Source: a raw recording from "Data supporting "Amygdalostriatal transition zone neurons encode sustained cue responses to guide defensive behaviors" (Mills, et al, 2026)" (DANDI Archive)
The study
The authors record neurons of the amygdalostriatal transition zone (ASt), between the amygdala and the tail of the striatum, in freely moving mice, to ask how they represent threat and reward cues and how this relates to defensive behaviour.

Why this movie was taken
It is one of many Miniscope recordings and was not chosen for what it shows. Male Drd2-Cre mouse J907 is in the conditioned context (Context A) on day 4 of contextual fear conditioning; the same mouse was also imaged in a control context. A one-photon head-mounted microscope images a calcium indicator (unnamed; brighter when a neuron is active) in Drd2-expressing neurons. Left: fluorescence, mostly out-of-focus glow. Right: local change from each pixel's baseline (30th percentile of the clip), smoothed, with diffuse background subtracted; active cells are bright spots, while paired light and dark edges are residual motion. The authors' motion correction was used. There are 178 frames about 0.34 s apart, each averaging 5 raw frames, covering 59.57 s from 799 s into the recording. No stimuli are logged, behaviour is not shown, and the scale is not recorded. The picture may be rotated or mirrored; slow changes may include bleaching.

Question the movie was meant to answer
Which Drd2 neurons, if any, change their calcium signal while the mouse is in the conditioned context, when, and for how long?

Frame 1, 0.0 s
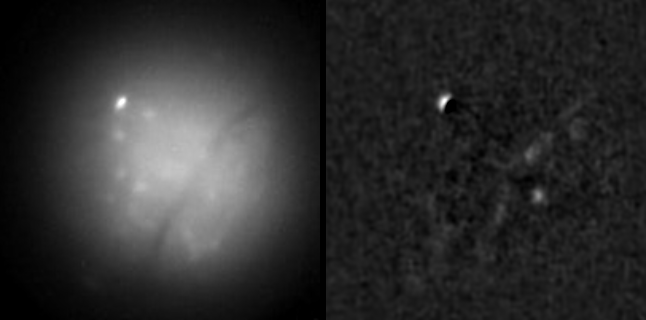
Drd2-expressing neurons of the amygdalostriatal transition zone are being imaged on day 4 of fear conditioning, while the mouse is in the conditioned context. In neighbouring striatum, most such cells are inhibitory spiny projection neurons that rest hyperpolarised and fire sparsely until convergent excitatory input depolarises them; dopamine acting on their Gi-coupled D2 receptors generally dampens that excitability. Spiking opens voltage-gated calcium channels, and the indicator reports the calcium rise, which typically outlasts the spikes. The recording asks which neurons become active here, and for how long; without behaviour or a stimulus log, activity cannot be tied to freezing or threat.

At this moment the population looks mostly quiet. One compact, soma-like spot beside the dark oblique band, probably a blood vessel absorbing light, stands above its own baseline without a matching dark edge, so it is the best candidate for an active neuron, perhaps caught partway through a transient. A weaker, elongated patch across the band could be another cell or vessel movement. The brightest cell-like body carries paired light and dark edges, so its signal reflects tissue displacement rather than demonstrable firing. Several other bodies glow faintly in raw fluorescence without rising above baseline, which suggests resting indicator signal rather than current activity.

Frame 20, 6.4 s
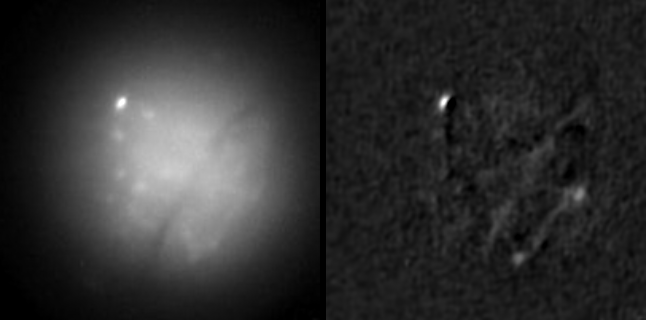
Drd2-expressing neurons appear to be taking turns with brief, separate calcium rises rather than firing together. The candidate beside the vessel loses almost half its signal by 1.0 s, then fades more slowly into background by about 4 s while staying in place. This supports a real transient already under way at the start, as calcium is pumped out and buffered after spiking stops.

A second compact spot is up by 4.4 s and has lost roughly half its signal a second later, when a third, nearer the edge of the lit tissue, has appeared; the third is past its peak but persists at 6.4 s. They are probably different neurons, since the second is still visible when the third rises. Such sparse, staggered firing would suit spiny projection neurons needing convergent input, though the drive is unknown.

By 6.4 s the tissue has shifted, as vessel and tissue edges show up as streaks, so the new spot at the far end of one streak is doubtful. The brightest body's light and dark sides keep swapping, which again indicates displacement.

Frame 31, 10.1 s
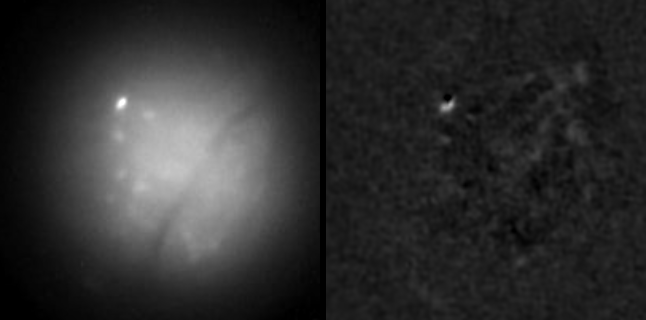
The doubtful spot at the streak's far end proves to be a probable Drd2 neuron with a complete calcium transient. It rises at about 6.4 s, peaks near 6.7 s, stays compact and in place as the streaks around it dissolve, loses half its signal within about a second and leaves only a trace by 9.4 s. A sharp rise and roughly three-second course fit a short burst of spikes followed by slower calcium clearance and indicator unbinding.

The third neuron, nearer the other end of the streak, is already declining as this one peaks. It was strongest at 5.4–6.1 s and is down to about a third by 7.1–8.1 s, so the two overlap but start about a second apart, again suggesting staggered recruitment. A weaker compact rise at 8.8–9.1 s lies just beside the third neuron rather than exactly on it, so it could be a neighbour or a small second rise seen at another focus; it is gone by 10.1 s.

The vessel darkens briefly at 7.4–8.1 s, more likely from movement, focus or blood volume than from neuronal inhibition. By 10.1 s no new cell is convincingly active; the brightest body still shows displacement.

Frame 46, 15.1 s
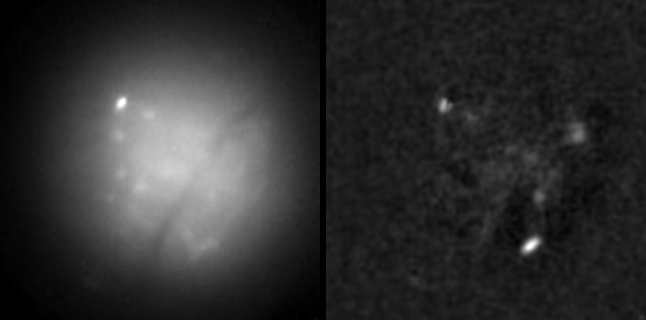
Two Drd2-expressing neurons beyond the vessel produce the clearest calcium rises so far, one after the other. The first is quiet at 11.8 s, strongly active by 12.8 s, then fades in place, halving in about 1.5 s, to a weak spot at 15.1 s. This fits a brief spike burst followed by calcium clearance. It lies exactly where the candidate beside the vessel was fading at 0 s, so this is probably the second transient of one neuron, and it makes that first, fainter signal more credible. A thin, curved line joins it to a weaker spot at 12.8 s, possibly a calcium-filled dendrite, but vessel-edge streaks in the same frame make movement an alternative.

Near that weaker spot, an elongated body is barely detectable at 14.1 s, peaks near 14.8 s and is still bright at 15.1 s. It also brightens in raw fluorescence without a matching dark edge, supporting firing in a second neuron. The handoff again suggests staggered recruitment, though not that one cell drives the other.

A broader patch near the tissue edge appears at about 10.4 s, weakens, then strengthens at 14.8–15.1 s, probably an out-of-focus neuron with renewed activity, although focus or blood-volume changes could contribute.

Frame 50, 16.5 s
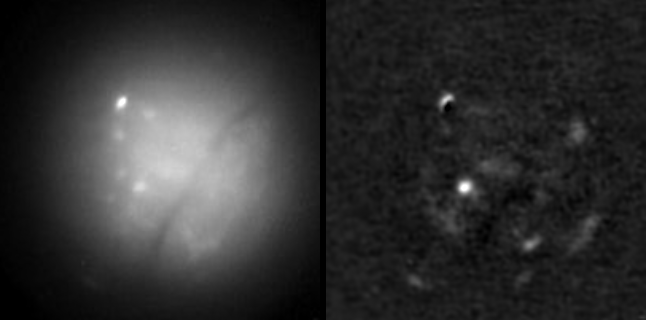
A Drd2-expressing neuron on the opposite side of the vessel now fires as the elongated neuron's calcium declines. It coincides with one of the bodies that glowed faintly at rest: still at baseline at 15.8 s, it starts to rise at 16.2 s and is intensely bright at 16.5 s. It also brightens in raw fluorescence, with no paired dark edge, which favours real calcium entry. Nearly the whole climb falls within one frame interval, about a third of a second, as a compact burst of spikes would produce; temporal smoothing of the change signal makes it look more gradual.

The elongated neuron fades in place from 15.1 s but remains above baseline at 16.5 s, so the two signals overlap although their onsets are staggered. The earlier neuron's trace is almost gone, consistent with calcium clearance.

The broad patch near the tissue edge persists, weaker. A diffuse curved band farther along that edge, present from 15.8 s, could be out-of-focus activity, but the brightest body's renewed light-dark pairing shows displacement, so movement is equally plausible.

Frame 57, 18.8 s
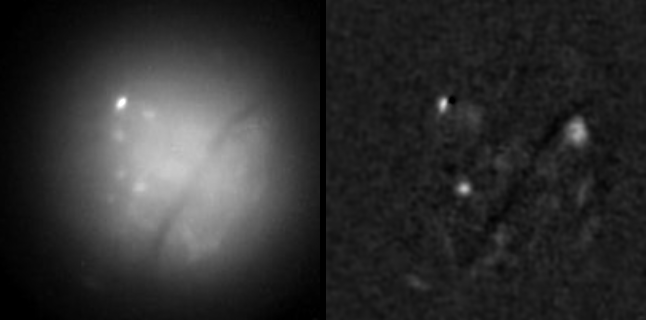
The Drd2-expressing neuron that had just begun firing reaches its calcium peak around 16.5–16.8 s, then declines steadily in place. It is dimmer but still clearly above baseline at 18.8 s, so the rise took well under a second and the fall has lasted about two. That asymmetry fits a short spike burst followed by calcium extrusion and indicator unbinding, with no sign of a second burst. The elongated neuron returns almost to baseline by 18.2 s.

Meanwhile the broad patch near the tissue edge strengthens gradually from 16.8 to about 18.5 s and holds. This is probably renewed activity in an out-of-focus neuron, or in two overlapping ones given its uneven interior. The adjacent vessel darkens most at 17.2–17.5 s, so movement or blood volume may contribute, but the patch stays bright as the vessel recovers, which weakens that explanation. The diffuse curved band fades, leaving its origin unresolved.

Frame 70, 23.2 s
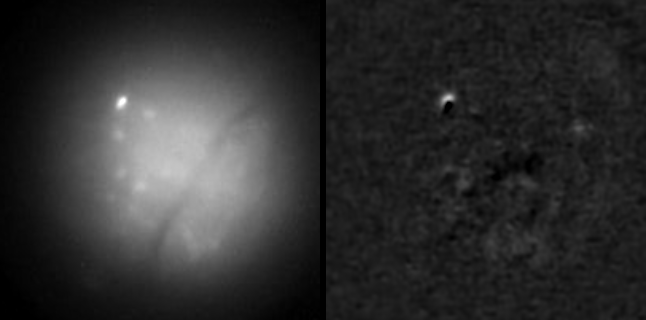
Both active Drd2-expressing neurons are returning to rest, and no new cell convincingly replaces them. The compact neuron across the vessel keeps dimming in place and is barely separable from background by 23.2 s. Its signal took about two seconds to halve, against about one and a half for the first neuron beyond the vessel, so its clearance is only moderately slower. The decline also pauses: the signal stays near a fifth of its peak from 20 to 22 s before falling again, so a few trailing spikes are a reasonable explanation, although no distinct second burst appears.

The broad patch near the tissue edge starts to weaken soon after 18.5 s and fades steadily to a trace. It keeps fading after the vessel's dark band has gone, which further favours a calcium transient over vessel movement. Both sources fade together, but their staggered onsets suggest overlapping clearance rather than shared inhibition.

A faint spot near the edge at 20.9 s comes with streaks and is gone by 21.9 s, so it is probably movement. The central dark patch at 23.2 s is too irregular and brief to read as silenced neurons.

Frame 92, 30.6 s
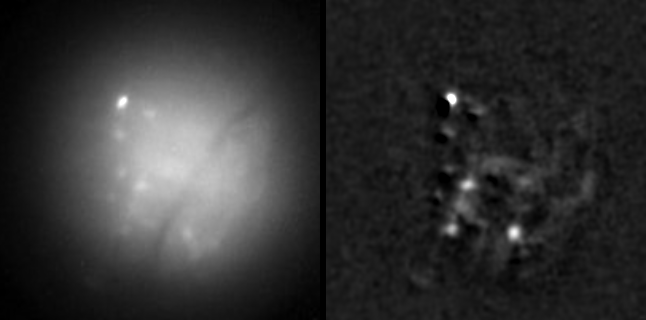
After a mostly quiet stretch, Drd2-expressing neurons become active close together. Three compact, soma-sized spots, absent at 29.3 s, stand out at 30.6 s, all rising within one frame. The one beyond the vessel is most convincing: it also brightens in raw fluorescence and lacks a paired dark edge. Across the vessel, one spot coincides with a resting body, probably the neuron that fired at 16.2 s, and another lies farther along the tissue edge. Shared excitatory input could recruit them together, but the tissue also shifts strongly, as neighbouring bodies show light-dark pairs, so those two are less certain. If real, this overlap qualifies the earlier picture of neurons taking turns.

The quiet is broken at 28.3 s by a compact spot beyond the vessel that largely fades within a second. It sits where the second spot fired at 4.4 s, so it is probably a brief second transient of that neuron; its curved tail follows the tissue edge and could be a process or movement. Before that, the vessel lightens along its length from about 25 to 27 s and recovers by 28.3 s, which suggests reduced blood volume or a focus shift rather than neuronal firing.

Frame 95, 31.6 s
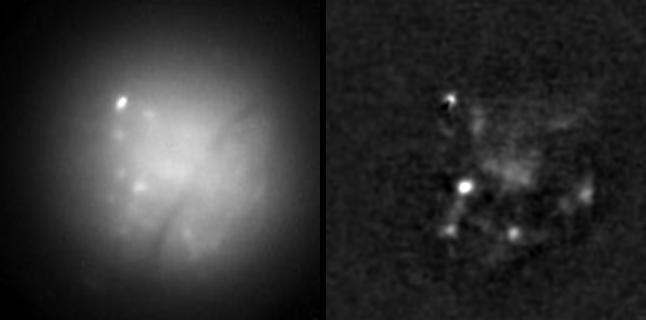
The active period peaks across much of the imaged Drd2 tissue. At 31.0 s the whole lit field reaches its brightest level so far, the glow being strongest near its centre, in step with the three spots. Summed calcium in out-of-focus neurons and neuropil would produce this, although the tissue is displaced most at the same moment, so a focus change may add to it.

The neuron across the vessel climbs sharply to its peak at 31.0 s and stays strong and round through 31.6 s, even as the light-dark pairs on neighbouring bodies largely disappear. Since the signal outlasts the tissue shift, displacement alone is an unlikely explanation. It matches the resting body that fired at 16.2 s, so this is probably its second transient.

The neuron beyond the vessel and the one along the tissue edge also peak near 31.0 s, then lose more than half their signal by 31.6 s but remain above baseline. Their persistence supports real, overlapping activity, perhaps from shared input.

A faint strand between the two cells across the vessel could be a calcium-filled process or out-of-focus signal. A patch condensing at the far tissue edge by 31.6 s lies beside the site of the third neuron from 5.4 s, so it may be a neighbour or focus change.

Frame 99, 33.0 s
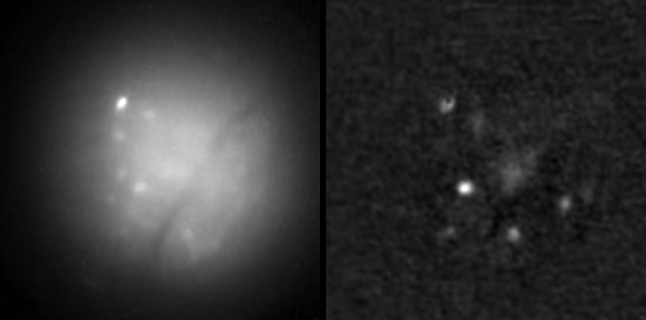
Another Drd2-expressing neuron joins this active period while the calcium signals of the others decay. Just inside the patch at the far tissue edge, a compact soma appears by 32.0 s, peaks near 32.3 s and has halved by 33.0 s. This looks like a brief spike burst. The patch and the soma are both visible at 32.0–32.3 s, so they are probably separate sources. The patch itself fades almost completely, which leaves deeper activity or focus change possible.

The neuron across the vessel remains the strongest but has lost about two fifths of its peak in the two seconds since 31.0 s; saturation of the change signal makes it look steadier than it is. This is still the slowest fall in the group, so a large calcium load or some continued spiking could be stretching it. The neuron beyond the vessel drops to about a fifth of its peak by 32.6 s, then recovers to nearly half by 33.0 s while the tissue is almost still, probably from a few added spikes. The spot along the tissue edge falls to a trace, and the strand beside it vanishes by about 32.3 s, so a shared focus change remains plausible for both. Cells that overlapped are now diverging, so any common input did not impose one time course.

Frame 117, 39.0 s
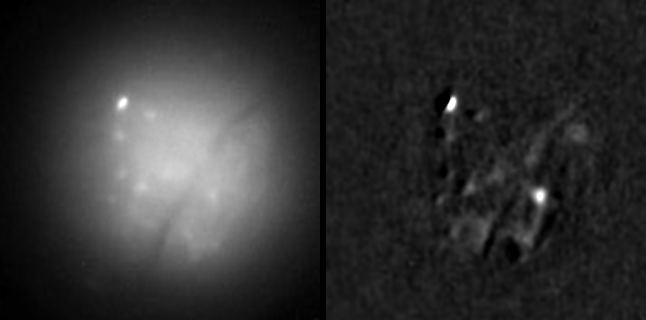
The period of overlapping activity ends and the Drd2-expressing population falls nearly quiet, until another neuron fires at the end. The neuron beyond the vessel drops to a trace by 34.0 s, so its recovery at 33.0 s was brief, as one small added burst would be. The neuron across the vessel instead dims steadily in place to a faint trace at 38.0 s. It needed about 2.7 s to halve, again longer than its neighbours, so slow clearance or a large calcium load may be characteristic of this cell.

The central glow stretches along the vessel at 34.0 s, vanishes, then returns weakly along it at 37.0 s, favouring blood-volume or focus changes over deeper firing.

By 39.0 s a compact soma beyond the vessel, absent at 38.0 s, is strongly bright. It also appears in raw fluorescence, supporting real calcium entry, and it holds the same place as the neuron that rose at 12.8 s and was fading at 0 s. This is therefore probably a further transient of a recurrently active cell. The tissue has shifted sharply, however, so its tail and the surrounding faint rings and streaks are probably movement.

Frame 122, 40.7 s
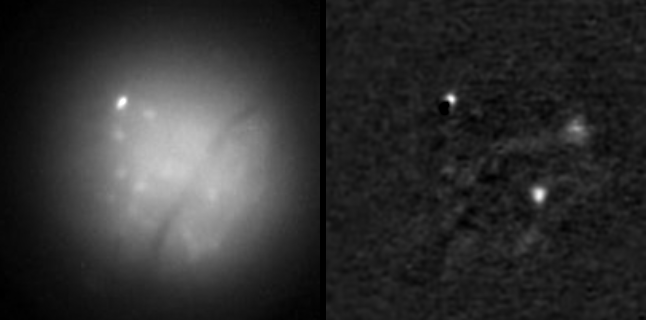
The Drd2-expressing neuron beyond the vessel goes through a genuine calcium transient. Its soma brightens further to a peak around 39.4–39.7 s, then dims in place, reaching about half by 40.7–40.9 s. It stays compact while the rings and streaks around it dissolve, so tissue shift cannot account for it. Its tail fades with those streaks, which supports the earlier reading of the tail as movement rather than a dendrite. The signal halves in about one and a half seconds, the same as after this cell's rise at 12.8 s, so a burst of spikes followed by ordinary clearance is enough; continued firing need not be invoked.

A broader source at the tissue edge, near the vessel's far end, strengthens from a dim patch at 39.0 s to a clear one by 40.0–40.7 s. It occupies the place of the broad edge patch that was active from about 10 to 23 s, so the same out-of-focus neuron or group probably becomes active again, overlapping the soma. The faint band leading from it follows the vessel until 40.0 s, then takes a different course, so a focus or blood-volume change is as likely as a neuronal process.

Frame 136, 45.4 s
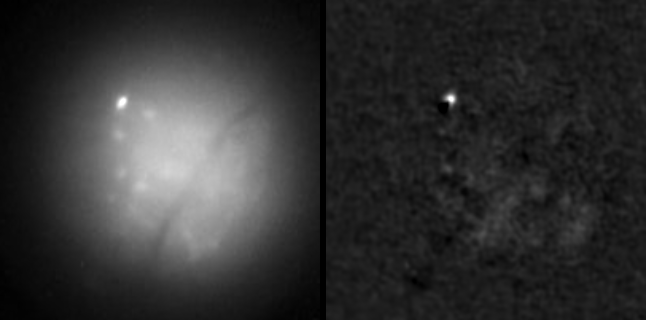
Both active Drd2-expressing neurons return toward rest, with at most a weak signal to replace them. The soma beyond the vessel dims steadily in place, losing most of its signal between 40.7 and 42.4 s and leaving only a trace by 43.8 s. That smooth fall suggests its spiking had stopped by about 40 s, with calcium extrusion and indicator unbinding dominating afterward. The broader source at the tissue edge fades over a similar period, which fits a transient in an out-of-focus neuron, though a focus change is not excluded.

The band leading from that source is almost gone at 41.4 s, reappears curved at 42.4 s, then the whole vessel lightens at 43.1 s and recovers by 43.8 s. Such rapid rerouting favours blood-volume or focus changes over a neuronal process.

Two faint spots appear beyond the silent soma in different places. The one at 44.8 s sits at the site of the neuron that fired at 32.0 s, rising quickly and halving within about half a second, so a small burst in that cell is plausible. The one at 43.8 s is weaker, and the diffuse patches at 45.4 s lack soma shape, so neither shows convincing activity.

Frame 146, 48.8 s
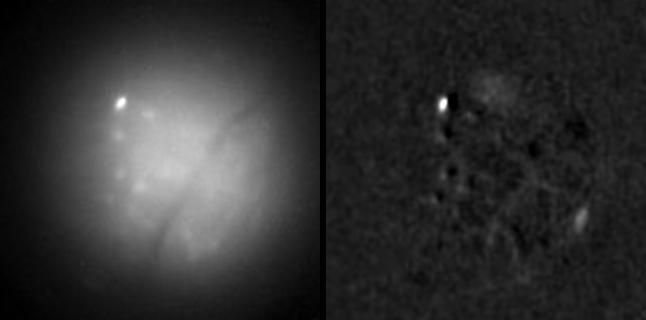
The Drd2-expressing population stays mostly quiet until a probable neuron beyond the vessel becomes active at 48.8 s. Its compact, elongated signal is absent at 48.1 s and has no matching dark edge, so a fast calcium rise from a spike burst is the likeliest reading. The tissue has shifted by then, with several resting bodies gaining dark flanks on the same side, so the signal needs to persist to be convincing. Those flanks reflect displacement, not silenced neurons.

One diffuse patch dismissed at 45.4 s now deserves more weight: it strengthens in place at 46.1 s, then nearly disappears by 47.1 s. The new spot arises within its area, so the two may be the same neuron or neighbours at different depths, although focus change could explain the patch.

Near the brightest body, another broad glow emerges by 47.1 s and strengthens slowly through 48.8 s. Its gradual growth could reflect out-of-focus activity or slow focus drift, as the brightest body's dark side rotates steadily over the same period.

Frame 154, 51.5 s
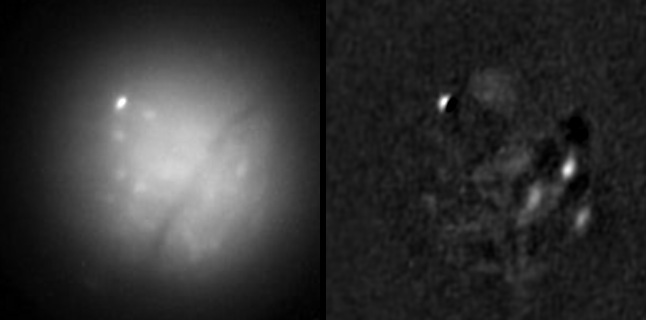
Drd2-expressing neurons beyond the vessel become active nearly together. Two signals absent at 50.5 s are present by 51.2 s and stronger by 51.5 s: a compact soma that also brightens in raw fluorescence, and a broader patch nearer the vessel that condenses into an elongated body. Near-simultaneous onset would suit shared excitatory input reaching neighbouring cells, as suspected at 30.6 s. The compact soma is the most convincing. Dark areas flank it, but the one farther along the tissue edge was there beforehand; the newer one could reflect movement or background subtraction rather than inhibition.

The neuron suspected at 48.8 s is less straightforward. Its signal persists at 49.1 s, smears into a curved band along the tissue edge by 49.8 s and fades, then a compact spot returns in nearly the same place by 51.2 s. Renewed firing is plausible, but a focus shift could blur and re-sharpen one source. The broad glow near the brightest body persists without a clear transient.

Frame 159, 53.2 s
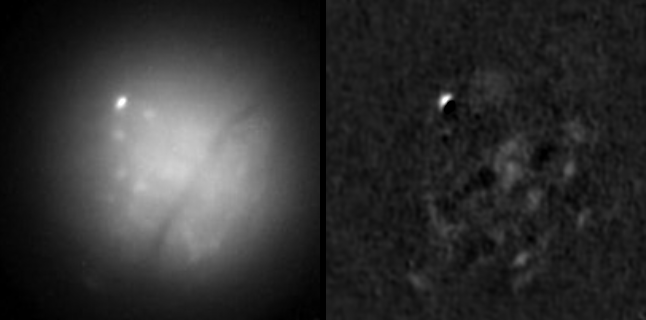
The three Drd2-expressing signals beyond the vessel decay together, so their shared episode was brief. The compact soma stays strong through 51.8 s, and all three then dim in place to faint traces by 53.2 s. This smooth fall fits spiking that had largely stopped by about 52 s, leaving calcium extrusion and indicator unbinding to dominate. Similar onsets and declines strengthen the case for a common input, though a focus change could add to the parallel dimming. The dark area farther along the tissue edge disappears by 52.2 s while the spots remain, so movement or background change is a better reading of it than inhibition, and it did not create them. The third spot fades without smearing again, which modestly favours renewed firing.

Across the vessel, a diffuse central glow strengthens until about 52.5 s and then weakens. The vessel looks sharper over the same period, so focus or blood-volume change is as likely as deep activity. A small spot near the far tissue edge at 53.2 s needs to persist before it counts as another active neuron.

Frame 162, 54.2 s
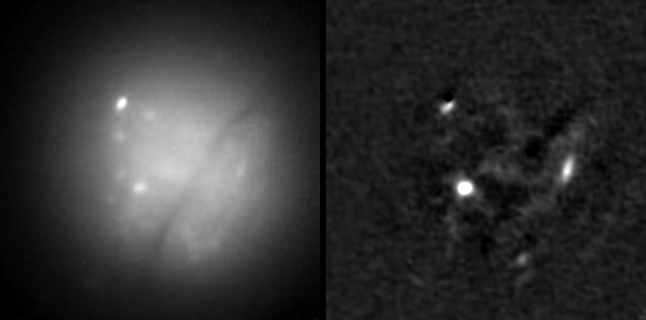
The Drd2-expressing neuron across the vessel fires strongly again. It is at baseline through 53.5 s, bright by 53.8 s and nearly twice as strong at 54.2 s, with matching brightening in raw fluorescence. Its position matches the resting body that fired at 16.2 and 30.6 s, so this is probably its third transient. The climb over two successive frames suggests continued spiking or slow indicator binding. Tissue shift cannot explain it: the brightest body's light-dark pair nearly cancels at 53.8 s and then flips, while this soma stays round and fixed.

Beyond the vessel, the compact soma that led the episode at 51.2 s re-brightens into an elongated body by 53.8–54.2 s, also in raw fluorescence and in the same place. Its calcium had fallen only to about a fifth and now returns to nearly the earlier peak, so it fires a second burst before full recovery. The overlapping rises could reflect shared input, although coincidence is possible.

The small spot near the far tissue edge peaks at 53.5 s and has lost most of its signal by 54.2 s. It sits where a neuron fired at 6.4–9.4 s, so a brief second transient is likely; the tissue shifted at the same moment, but the larger shift at 31.0 s produced no signal there, which weakens movement as a full explanation.

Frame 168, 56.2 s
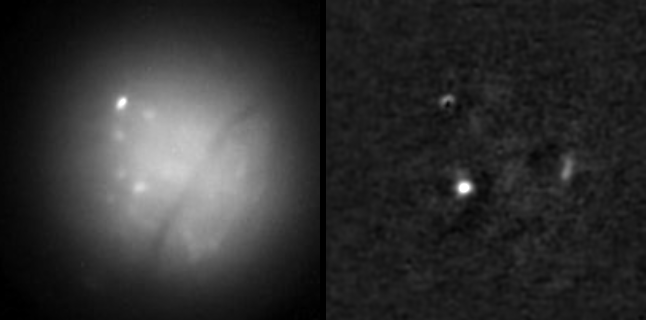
Both active Drd2-expressing neurons now move into calcium clearance, at different rates. The neuron across the vessel holds close to its peak from 54.2 to 54.9 s, then loses about two fifths of its signal by 56.2 s; saturation of the change signal hides much of this fall, so it still looks intensely bright. The brief plateau suggests spiking continued until about 54.9 s. The elongated neuron beyond the vessel peaks near 54.2–54.5 s and falls smoothly to about two fifths of its peak. Neither shows a second rise, so spiking has probably slowed or stopped, with extrusion and indicator unbinding taking over. The slower fall across the vessel fits this cell's earlier long transients, though a few trailing spikes could also sustain it. Both signals hold their place as the brightest body's light-dark pair collapses by 55.9 s, so tissue shift cannot account for them.

The spot near the far tissue edge fades to a thin streak by 55.5 s. A soft patch beside a resting body near the brightest one, clearest at 54.9–55.5 s, lies on the same side as the brightest body's light edge, so displacement is likelier than firing.

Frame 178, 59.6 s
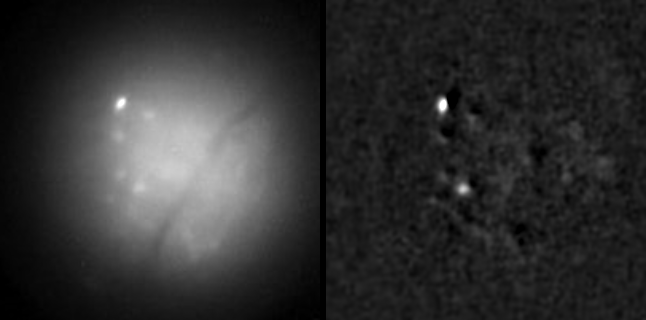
The Drd2-expressing neuron across the vessel spends the last seconds clearing calcium, with no sign of a new burst. Its signal shrinks and dims steadily, under half its peak at 57.9 s and about a quarter at 59.6 s, some six seconds after it began to rise. All three of its probable transients fell slowly: they took about 2.1, 2.7 and 3.0 s to halve, longer as the peak grew, which would fit larger calcium loads or longer firing taking longer to clear. Their uneven spacing, roughly 14 and 23 s, gives no hint of a rhythm.

The elongated neuron beyond the vessel falls to about a quarter of its peak by 56.9 s, then stays near that level until 58.9 s before fading. The small spot near its lower end at 58.6–58.9 s adds no rise to this remnant, and it appears while the tissue is shifting: the brightest body's light-dark pair grows from 56.9 s and neighbouring resting bodies gain dark flanks. Residual calcium with some movement is therefore likelier than renewed firing. The central patch at 57.2–57.9 s changes shape and fades, favouring focus or blood volume over deeper activity.

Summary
Drd2-expressing neurons in striatum are typically inhibitory projection cells that stay quiet until convergent excitation makes them spike. Calcium then enters quickly and is cleared more slowly. This population followed that pattern, with sparse, brief calcium rises separated by quiet stretches. From 0 to 15 s, single cells rose mostly in turn for roughly two to four seconds. A neuron across the vessel rose at 16.2 s and faded by about 23 s, overlapping a probably out-of-focus source near the tissue edge. Several cells overlapped from 30.6 to 33 s, including that same neuron, as the whole lit field reached its brightest. A cell beyond the vessel, at the site already active at 0 and 12.8 s, rose again at about 38.7 s and was nearly at rest by 43.8 s. Three signals beyond the vessel rose and fell almost together from 51.2 to 53.2 s, and one of them fired again at 53.8 s. The neuron across the vessel rose a third time at 53.8 s and was still above baseline at 59.6 s. Tissue movement, focus and blood volume also changed throughout, leaving many diffuse signals unresolved.

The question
The movie answers partly. Several Drd2 neurons change their calcium signal. The clearest is the neuron across the vessel, active at about 16–23, 30.6–38 and 53.8–59.6 s, the last cut off by the end. A soma beside the vessel on its other side was active at the start, at 12.5–17 and at 38.7–43.8 s, always in one place. Other convincing cells beyond the vessel fired at 14.5–18, 30.6–34, 32–34 and, twice in one cell, 51.2–53.2 and 53.8–59 s. Weaker sites probably fired twice: at 4 and 28.3 s, 6.4 and 53.5 s, and 48.8 and 51.2 s. The broad edge source is less certain. Exact neuron count needs cell extraction. In a one-minute clip of the same mouse in the control context, at least four of these sites also show transients, including the soma beside the vessel, so activity at those sites is not exclusive to the conditioned context. Without behaviour or stimuli, nothing here links it to threat.

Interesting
The neuron across the vessel clears slowly, halving in about 2.1, 2.7 and 3.0 s as its peaks grow, while most other clear transients halve in about 0.5–1.5 s. It may carry larger calcium loads, fire trailing spikes, or hold more indicator. I am confident of the recurrence and slowness, less of the cause. Deconvolution over the full recording, or slice recordings with imaging, could test this.

Activity is sometimes staggered but sometimes clustered, at about 31 and 51.5 s. Clusters could reflect shared excitatory input; co-activity in other striatal regions is greater among nearby neurons and has been attributed to such input [PMC12844889]. Confidence is low to moderate, because two episodes are few, and the larger, at 31 s, came with the greatest tissue displacement. Compare pairwise coactivity with time-shuffled traces after motion correction, aligned to behaviour and in both contexts.

The brightest body shows displacement but no convincing transient. Its core is saturated in this display, so small changes could be hidden, but its halo stays nearly steady. In the control-context clip a body at the same place is at least about seven times dimmer above its surroundings, while neighbouring resting bodies are similar. Fixed autofluorescence is therefore an unlikely explanation; sustained high calcium, an unhealthy cell or a focus difference remain possible. Full-session traces, the order of the two sessions, a calcium-independent reference channel and histology could distinguish these.

